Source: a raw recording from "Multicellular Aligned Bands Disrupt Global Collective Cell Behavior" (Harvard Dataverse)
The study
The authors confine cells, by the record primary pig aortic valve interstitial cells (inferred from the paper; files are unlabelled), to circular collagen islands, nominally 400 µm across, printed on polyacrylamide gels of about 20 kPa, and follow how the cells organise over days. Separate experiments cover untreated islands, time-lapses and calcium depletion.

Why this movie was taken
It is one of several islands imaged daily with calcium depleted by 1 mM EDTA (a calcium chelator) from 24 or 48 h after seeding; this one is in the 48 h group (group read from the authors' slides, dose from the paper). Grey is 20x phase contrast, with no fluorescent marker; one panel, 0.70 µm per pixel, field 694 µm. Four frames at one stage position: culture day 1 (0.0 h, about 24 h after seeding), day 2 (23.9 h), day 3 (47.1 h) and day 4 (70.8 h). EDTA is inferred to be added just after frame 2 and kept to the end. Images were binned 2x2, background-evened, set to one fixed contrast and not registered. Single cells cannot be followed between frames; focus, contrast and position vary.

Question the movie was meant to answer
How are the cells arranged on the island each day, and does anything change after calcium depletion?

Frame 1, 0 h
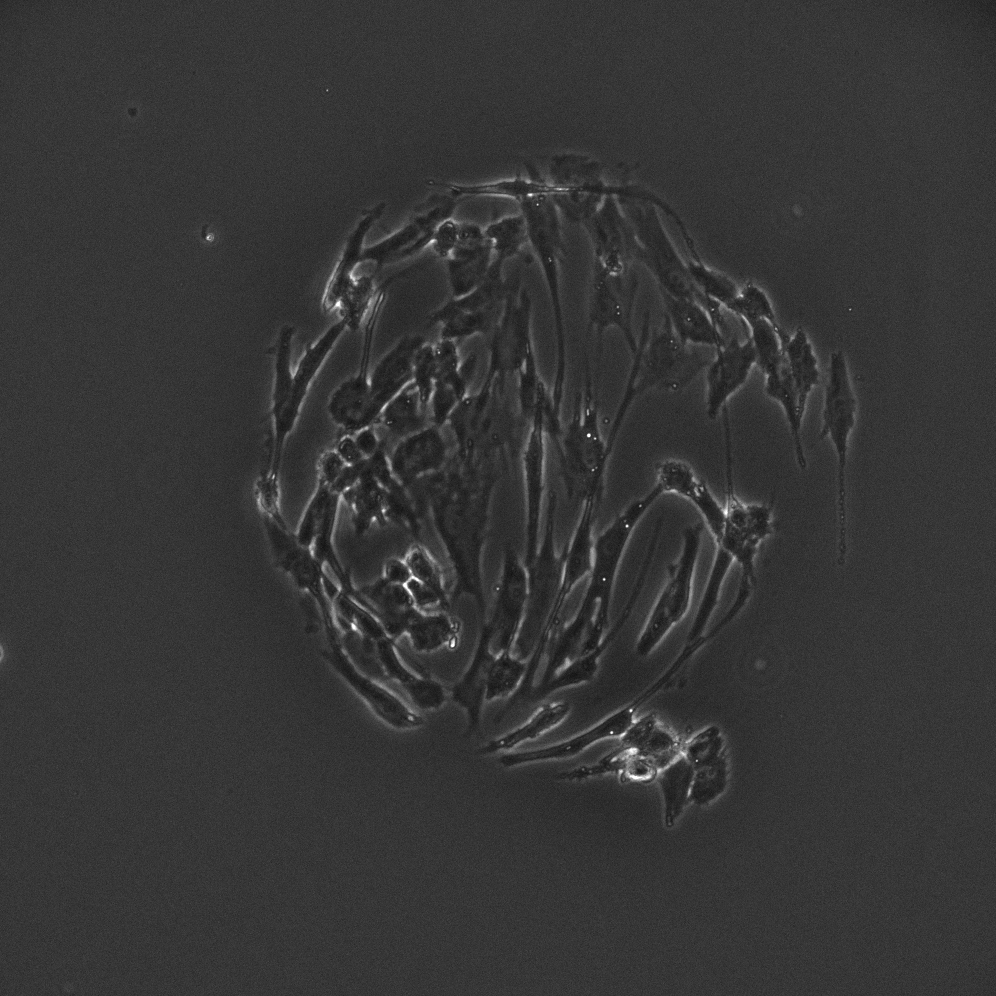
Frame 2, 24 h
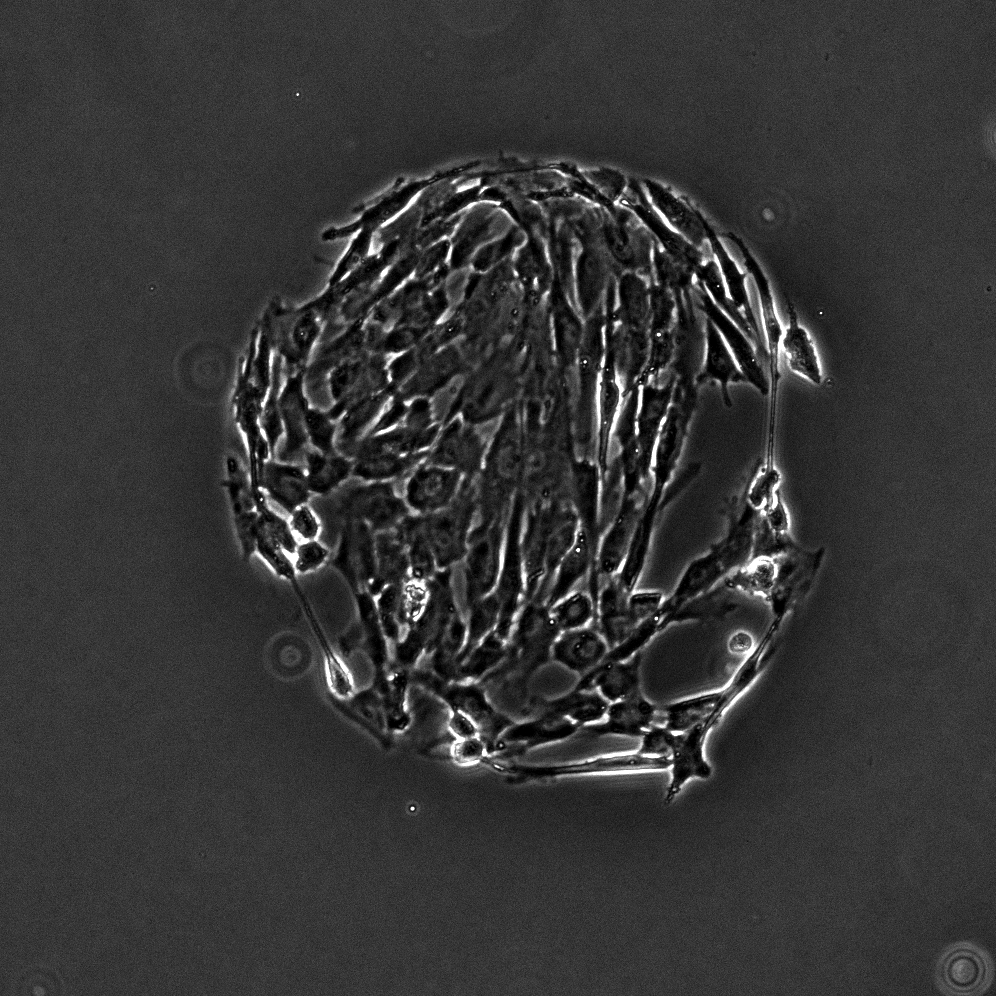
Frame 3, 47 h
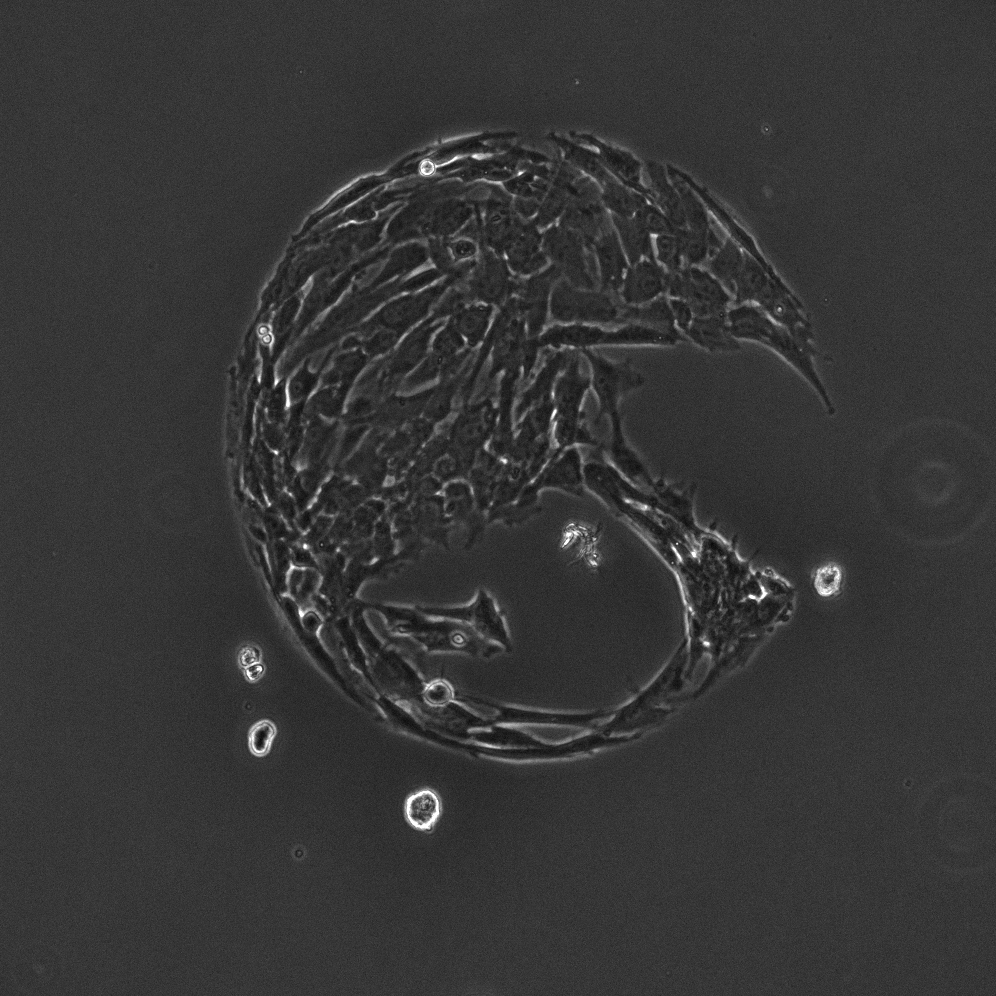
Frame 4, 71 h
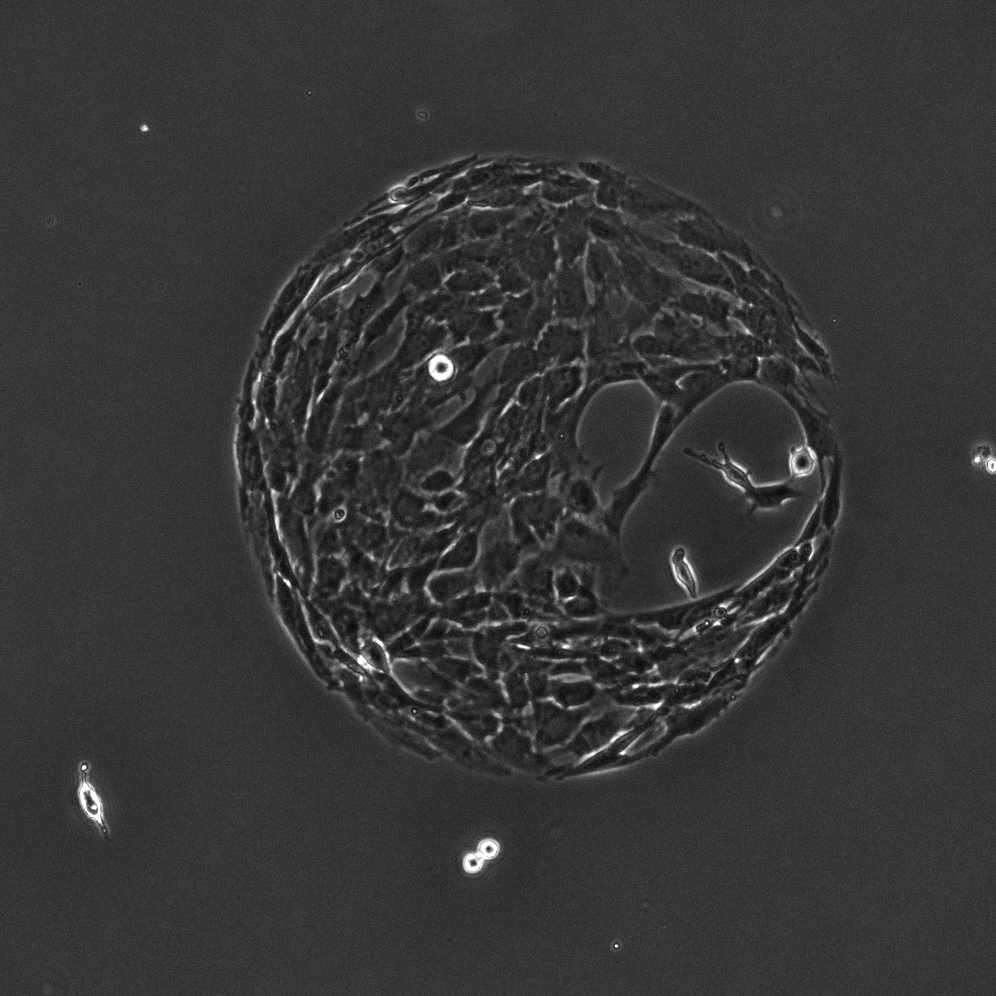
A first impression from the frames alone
The larger, cell-enclosed hole fills while the notch persists as the residual gap. Seen: relative to the island outline, the gap at 71 h lies mainly where the open notch was at 47 h, plus ground formerly under the oblique strand. The larger lower hole, ringed by cells at 47 h, is almost wholly covered. Inference: closure was not simply largest-last. A hole with cells on every side has more edge to advance from, whereas the notch had to be sealed at the rim first. Poorer adhesion under the notch is an alternative.

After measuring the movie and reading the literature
One gap in a cell island filled first
On one small disc of cells, two bare patches of about equal size were seen on day 3, and by day 4 the one ringed by cells had almost filled while the one open to the disc's edge had been sealed there and partly filled; one pair of daily snapshots cannot show why.

On day 3 (47 h) this island of presumed valve interstitial cells, inferred to be about a day into EDTA, had two bare areas: a lower hole ringed by cells and a right-hand notch open to the rim, parted by an oblique strand. On day 4 one gap remained, at the right.

What is seen, in 1 of 1 such pair: 94% of the old hole is covered at 71 h, against 65% of the notch. Two registrations and four thresholds agree. The outline and one fixed mark give nearly the same shift. The images are single phase-contrast frames, binned and background-evened; no projection or averaging over time is involved, and such processing could hardly create or fill areas this large. Daily sampling is the real limit: a gap could close and reopen unseen.

Two details fail. The gaps were near-equal (16,100 and 15,600 um2), unless the tongue inside the hole is counted. And only about half of the final gap is old notch; about two-fifths is ground that was covered the day before. Placing the gap at random overlaps the hole this little in 55% of trials, so location proves little.

The histories differ. The hole's ground was 4% bare at 24 h, the notch's 43%, so the hole was a fresh opening and the notch lay where cover had long been sparse.

The cause is untested. The hole has more cell-lined boundary. If every edge advances equally by the distance fitted to enclosed patches, the cover of rim-open patches is predicted within 0.10 in 7 of 8 intervals from four islands, with one clear miss. Thus the amounts need no special rule for enclosed holes. But the model does not place the residue better than random blobs, and adding a sealed rim as a source does not help. The rim is sealed while the interior is bare; cells moved along the rim or the strand rearranged, and the order is unseen.

It does not generalise from these data. None of 5 other movies has such a pair, and smaller patches show no significant difference at matched depth (p=0.62). Two enclosed patches of this very island failed to close in the previous interval. No untreated island was compared, so no EDTA effect is claimed.

The source paper could not be opened and the record is silent. The nearest opened paper, PMC4799373, shows fibroblast tissues closing enclosed holes within a day; PMC4510701 shows that gap shape governs epithelial closure. What is left is a single example of a known kind.

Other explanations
1. Collective rearrangement, about 30% as the main cause, and likely in addition to filling: the strand swings or retracts, covering the hole and baring new ground. For: 38-45% of the final gap was covered at 47 h and filling models fail on location. Against: nothing direct; cells cannot be tracked.
2. Poor adhesion or persistently low density on the right, about 10%. For: notch ground was already 64% and 43% bare on days 1-2. Against: 65% of it, with the whole outer rim, is covered at 71 h.
3. Full closure then a new opening, about 7%. For: the hole itself opened within one interval. Against: no direct evidence; untestable at one frame a day.
4. Artefact of registration or segmentation, about 3% for the hole-versus-notch contrast. Against: two registrations and four thresholds agree. Residual risk: only one mark matched automatically, and very thin spread cells could be read as bare.

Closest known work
Nearest: PMC4799373 (passages opened). Fibroblast microtissues close enclosed holes within 24 h at a constant area rate independent of initial size, edge cells moving tangentially. Same: mesenchymal cells close an enclosed hole in about a day. Differs: 3D collagen, cut wounds, no rim-open gap.
PMC4510701 (passages opened): in MDCK gaps of set shape, edge speed depends on local curvature. Same: gap shape governs closure. Differs: epithelium, stencil gaps, no finite island.
PMC4831833 (passages opened): boundary shape affects edge speed in spreading MCF7 and MDCK sheets. Differs: outward spreading.
PMC12527913 (passages opened): crawling at convex, purse-string at concave epithelial edges. Differs: mechanism, epithelium.
PMC4309897 (not opened; abstract): contractile closure over non-adherent gaps.
Left as new: only one example of an enclosed and a rim-open gap side by side on a finite island.

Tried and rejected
Equal advance as a full explanation: rejected for location. Sealed-rim source: rejected. Enclosed-versus-open as a general rule: not significant after depth matching (p=0.22; that hand-copied table omitted main frames 2-3; with every 48 h-group interval p=0.62). 'Enclosed patches always close': contradicted, since two enclosed patches of this same island stayed 77% and 36% bare from 24 to 47 h. Rotation by texture for frames 2-3 gave an unreliable -140 degrees (0.36 against 0.25 at 0), though one mark matched the plain shift. Late EDTA-24h circle fits are poor. Tests needed but not possible here: time-lapse of closure, cell tracking, replicate pairs, untreated matched islands.

